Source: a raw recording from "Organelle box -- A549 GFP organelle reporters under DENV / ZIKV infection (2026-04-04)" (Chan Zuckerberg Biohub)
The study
Live A549 human lung adenocarcinoma cells, each well carrying one GFP-tagged organelle marker, were imaged in 3D every 6 h on a spinning-disk confocal, either uninfected or infected with Dengue or Zika virus. The GOLGA2 line has two wells per condition, with 18 fields per condition. The collection allows organelles to be compared across conditions over time.

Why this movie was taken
It is one uninfected control field (well B1), not chosen for what it shows. Left: GFP-tagged GOLGA2, a Golgi marker, as the archive's maximum projection, which may not span the whole cell depth; gamma 0.7 and fixed contrast, so the brightest parts can saturate. Right: label-free phase of the same field, one plane. Scale 0.352 µm per pixel, about 210 µm per panel. Five frames at 0, 6, 12, 18 and 24 h after the first; in the infected wells, filming began a few hours after virus was added (dose not given). Cells can move, divide or detach unseen between frames. No added correction for bleaching, drift or focus. The virtual nucleus and membrane stains are not shown, and no channel reports infection.

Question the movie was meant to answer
Without virus, what do the Golgi marker's shape, position and brightness, and the cells' number and form, do over 24 h, as a baseline for the infected wells?

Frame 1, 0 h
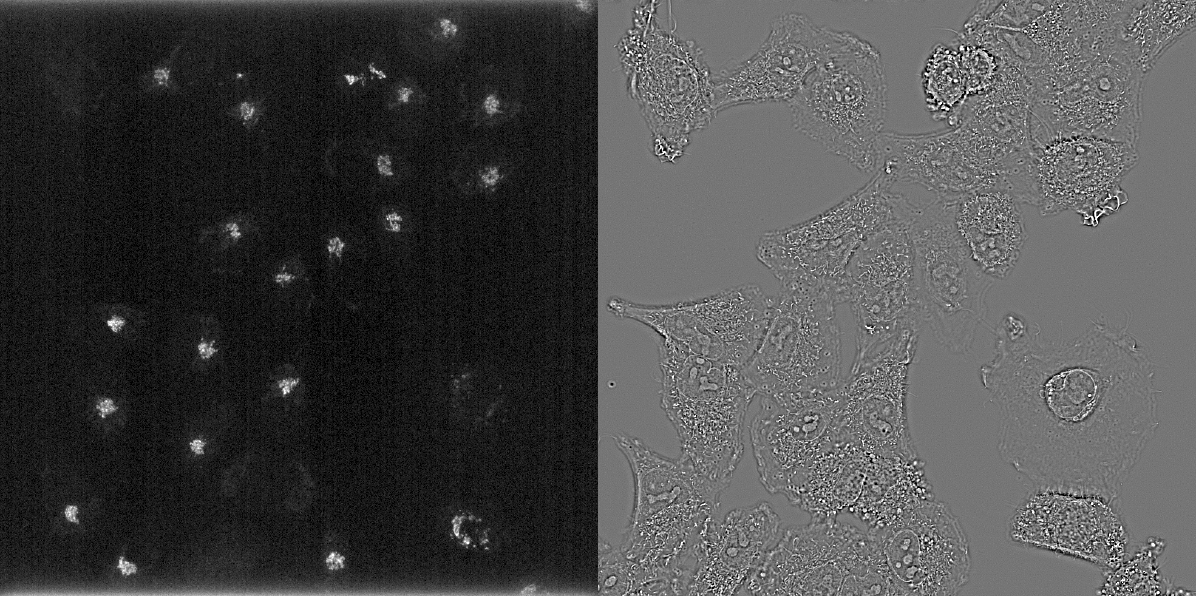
These A549 cells, from a lung epithelial tumour, carry GFP on GOLGA2 (GM130), a matrix protein on the cis face of the Golgi. From other work, GOLGA2 helps tether vesicles arriving from the ER and link stacks into a ribbon, while dynein gathers that ribbon along microtubules near the centrosome. The ribbon comes apart at mitosis and reassembles in the daughters. Dengue and Zika remodel ER membranes and use the secretory pathway to mature, so this uninfected well shows how much the Golgi varies without virus.

At the start, most cells hold one compact cluster beside the nucleus, and the close-up resolves it into knots and short strands, as expected of an interphase ribbon. Weak signal around some clusters may be cytosolic or dispersed marker. The cells are mostly spread, with clear nucleoli, and form connected islands with open substrate to grow into.

There are exceptions even without virus. The very large, flat cell has only faint, scattered puncta around its prominent nucleus, and the granular cell beneath it has a broken, partly ring-shaped Golgi. A rounded, coarse-textured pair near the upper edge coincides with two bright clumps; it could be newly divided daughters or dying cells, which one frame cannot settle.

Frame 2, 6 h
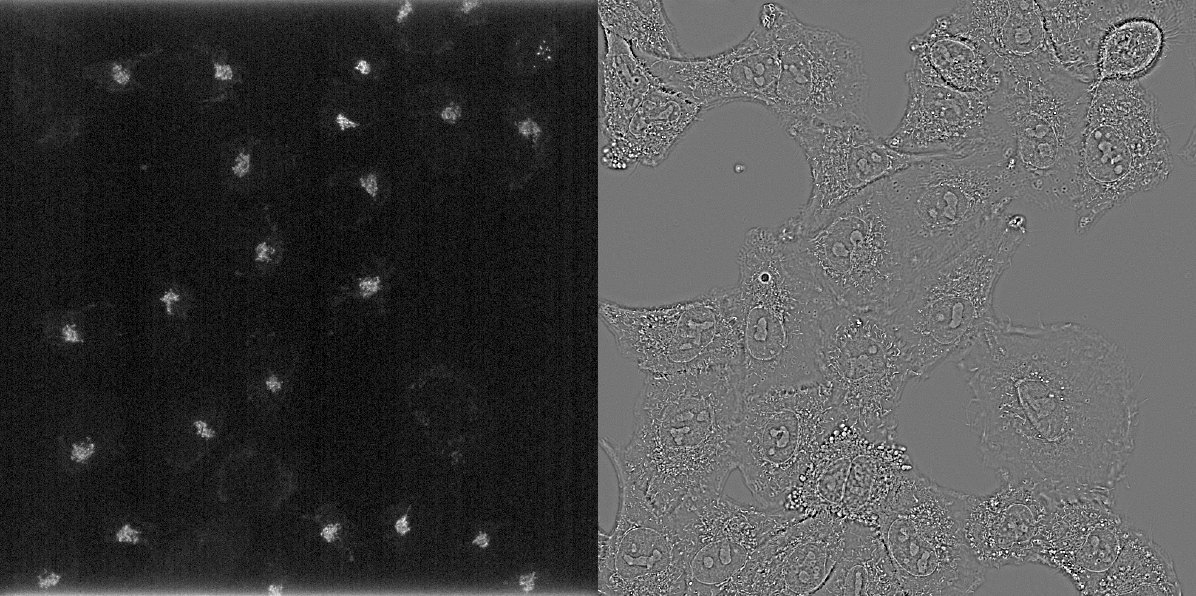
The rounded pair near the upper edge was most likely a newly divided pair of daughters. Two more spread neighbours now occupy that spot, each with its own compact GOLGA2 cluster, which favours division over death. The granular cell below the giant cell may also have divided: two cells now lie there with one compact cluster each, though a neighbour could have moved in unseen. If so, its broken Golgi was probably premitotic.

About 65 µm farther along the upper edge, another cell has rounded up and its GOLGA2 is scattered into small puncta. This fits mitotic Golgi disassembly, although no chromosome marker confirms it.

Elsewhere, cells shift and spread while their ribbons stay compact and similarly bright, changing only in outline. The weak states persist in at least four places. The giant cell keeps faint, dispersed puncta around a nucleus that now looks creased. A granular, apparently binucleate cell has only a weak perinuclear halo. Cells at the upper left and at the lower edge show a diffuse haze about twice the local background and no cluster, as cells there did at 0 h; that haze could be weak marker or autofluorescence. Dispersed, dim or undetected Golgi thus also occurs without virus.

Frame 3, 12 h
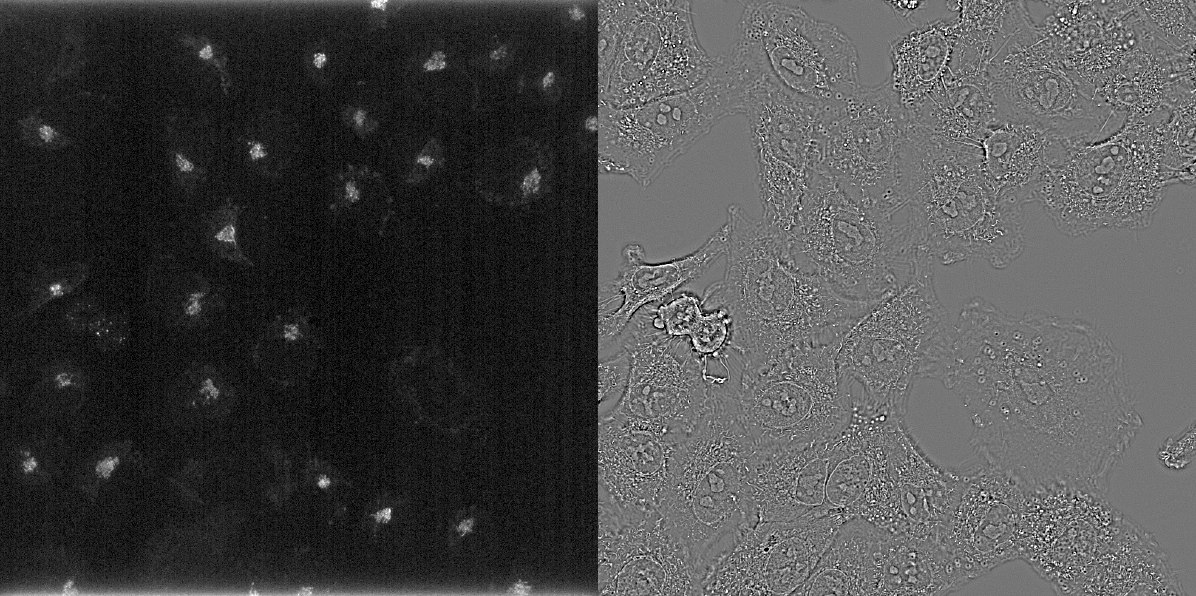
A cell at the left edge of the sheet is finishing division. Two small, rounded daughters lie pressed together, with thin processes that are probably retraction fibres, and their GOLGA2 is split into scattered puncta, more obvious in one daughter, with no ribbon in either. From other work, CDK1 phosphorylates GOLGA2 at mitotic entry, blocking vesicle tethering, and ribbons re-form after exit, so this pair was probably caught before reassembly. Its form supports division over death, without a chromosome marker to prove it.

The cell rounded at 6 h near the upper edge is gone; spread cells with compact clusters occupy that region. This fits division and Golgi recovery within 6 h, though migration prevents firm pairing.

Most other cells keep one juxtanuclear cluster, some compact, others triangular or looser. The giant cell retains faint puncta, and the apparently binucleate cell still has only weak signal flanking its nuclei. Unlike mitotic dispersal, these weak states have lasted between frames, suggesting low marker expression or a stable altered Golgi.

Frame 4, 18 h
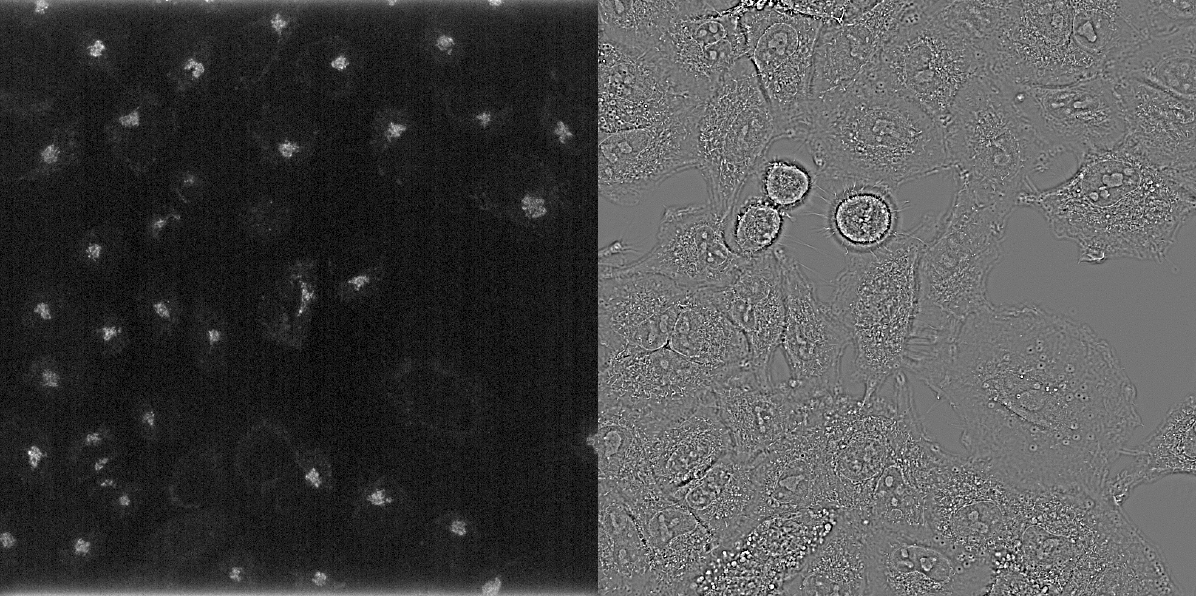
Three stages of division and Golgi recovery now coexist in the sheet. In the upper middle, a large round cell anchored by fine retraction fibres has lost its ribbon: its GOLGA2 is a faint haze with a few puncta, consistent with mitotic disassembly. Next to it, two smaller round cells are probably sister daughters already rebuilding, each with a dim cluster plus a strand nearer their shared contact. At lower left, two flatter cells meet at a sharp border, and each has two clusters: a larger one on the far side of its nucleus and a smaller one beside the border. From other work, the Golgi re-forms in telophase as a larger ribbon near the centrosome and a smaller one near the midbody, which then crosses the nucleus to fuse with the first [PMC4679863]. Both pairs match that pattern, and the flatter pair is probably further along.

The rounded pair at the left edge at 12 h is gone. Spread cells with compact clusters fill that region, supporting another recovery within 6 h, though migration blurs identity. Cells also cover more ground: substrate still open in the field has fallen to about 7%, half that at 12 h.

Interphase ribbons vary too: one granular cell has a long ribbon. The giant cell keeps its faint perinuclear signal. Where the apparently binucleate cell lay, two nuclei are now well apart, each ringed by its own faint halo, so they may be two neighbouring dim cells rather than one.

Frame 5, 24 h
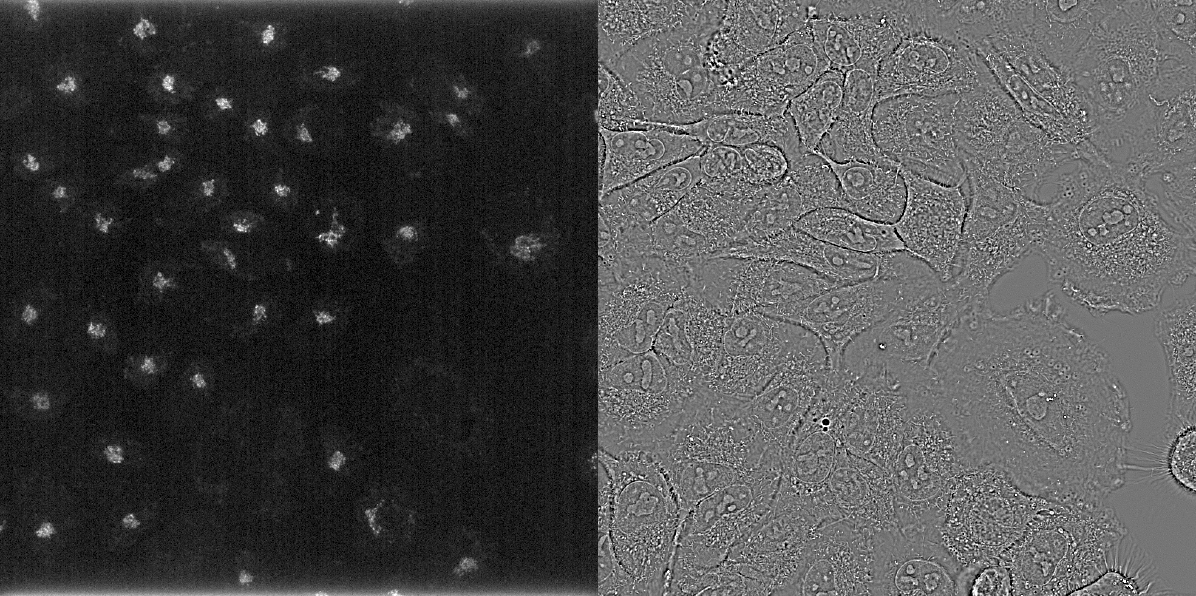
The dividing cells in the upper middle have probably returned to interphase. None there is now fully round, and closely packed, spread or elongated cells fill the former opening, most with one compact GOLGA2 cluster. Two nuclei within one refractile outline, each with a cluster, are probably recent sisters. This again fits Golgi reassembly within 6 h. Clusters are clearly denser here than at 18 h, but division and inward migration may both contribute, and daughters cannot be matched to parents.

At lower left, the four clusters of the presumed sister pair have given way to two. Two cells still abut there, each with a single cluster on the side of its nucleus away from the shared border. That is what merging of the smaller, border-side Golgi into the larger one would leave, unless other cells replaced the pair unseen. Interphase Golgi still varies: some ribbons are elongated or branched, a granular cell near the lower edge has a broken arc around its nucleus, and the large cell at the right has a looser cluster than before. The giant cell persists with its Golgi signal now barely detectable.

A rounded cell with retraction fibres at the right edge is probably entering or leaving mitosis, since a GOLGA2 cluster still overlaps its visible part. Two more rounded cells are cut off by the lower edge, where their Golgi cannot be read. The uninfected baseline is thus a growing sheet, with only about 3% of the field still open, and mostly stable, compact Golgi, interrupted by apparent mitotic dispersal and a few persistently dim cells.

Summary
GOLGA2 marks the cis-Golgi, which interphase cells gather into a ribbon beside the nucleus and, from other work, dismantle for mitosis. Over 24 h this uninfected A549 sheet kept growing: distinct Golgi clusters numbered about two dozen at 0 h, changed little to 12 h, then reached about 35 at 18 h and 40 at 24 h. Cells filled the open substrate, which fell from about 30% of the field to 3%, though migration may also contribute. Most cells kept one compact juxtanuclear cluster, in shapes from tight to triangular or elongated.

Every frame held rounded cells that were probably mitotic or newly divided. A round cell at 6 h had scattered puncta, sister daughters at 12 h had no ribbon, and at 18 h a round cell with only haze lay beside daughters rebuilding theirs. By the next frame each site held spread or elongated cells, most with compact clusters, so dispersal and recovery probably take under 6 h. A second, flatter sister pair at 18 h had two clusters per cell; at 24 h two cells there had one each. A giant cell and several others instead stayed dim or without a visible cluster from frame to frame.

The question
The movie answers this partly. Without virus, the usual Golgi is one compact juxtanuclear cluster (all frames), while cells multiply and pack more tightly (0 versus 24 h). Dispersed Golgi also occurs, briefly in probable mitoses (6, 12, 18 h) and lastingly in the giant cell (0 to 18 h, barely detectable at 24 h). Split Golgi follows division (18 h), and broken or looser Golgi appears in unrounded cells (0, 24 h), so fragmentation alone would not indicate infection.

Brightness is answered least well. Clusters stay readily visible, but typical cluster area fell from about 36 to 30 µm² and summed signal by roughly a quarter, mostly between 6 and 12 h. Smaller daughters, bleaching or focus could each explain this, and fields from the second uninfected well showed a smaller fall or none, so it is not a general trend. Saturation and limited projection depth add uncertainty. Six-hour gaps prevent lineage tracking, and a single field cannot set normal frequencies.

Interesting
1. The giant cell never divides visibly and has weak, scattered perinuclear GOLGA2. Other cells are also dim: two adjoining nuclei with faint halos, which looked like one binucleate cell until they lay well apart at 18 h, and cells at upper left and at the lower edge with only diffuse haze. The giant cell may be polyploid or senescent with altered Golgi, but dimness in ordinary-sized cells makes low marker expression a strong alternative, so a link with size or nuclear number is not established. DNA content, senescence markers and antibody against endogenous GOLGA2 and a trans-Golgi protein would separate these.

2. At 18 h, two pairs of probable sisters each show two Golgi parts per cell, one nearer the shared contact. In the flatter pair the outer part is larger, and at 24 h one outward-facing cluster remains in each cell at that site. This fits two-site reassembly followed by fusion, as described in telophase and cytokinesis [PMC4679863], with moderate confidence from two pairs. Imaging every few minutes with centrosome and midbody markers would test it.

3. Several small, sharply bordered cells crowd the upper middle at 24 h, near the 18 h divisions. They could be a local burst of division or neighbours drawn into the gap. The crowding is clear, but its cause is uncertain. Nuclear tracking at short intervals, with and without a division inhibitor, would distinguish them.

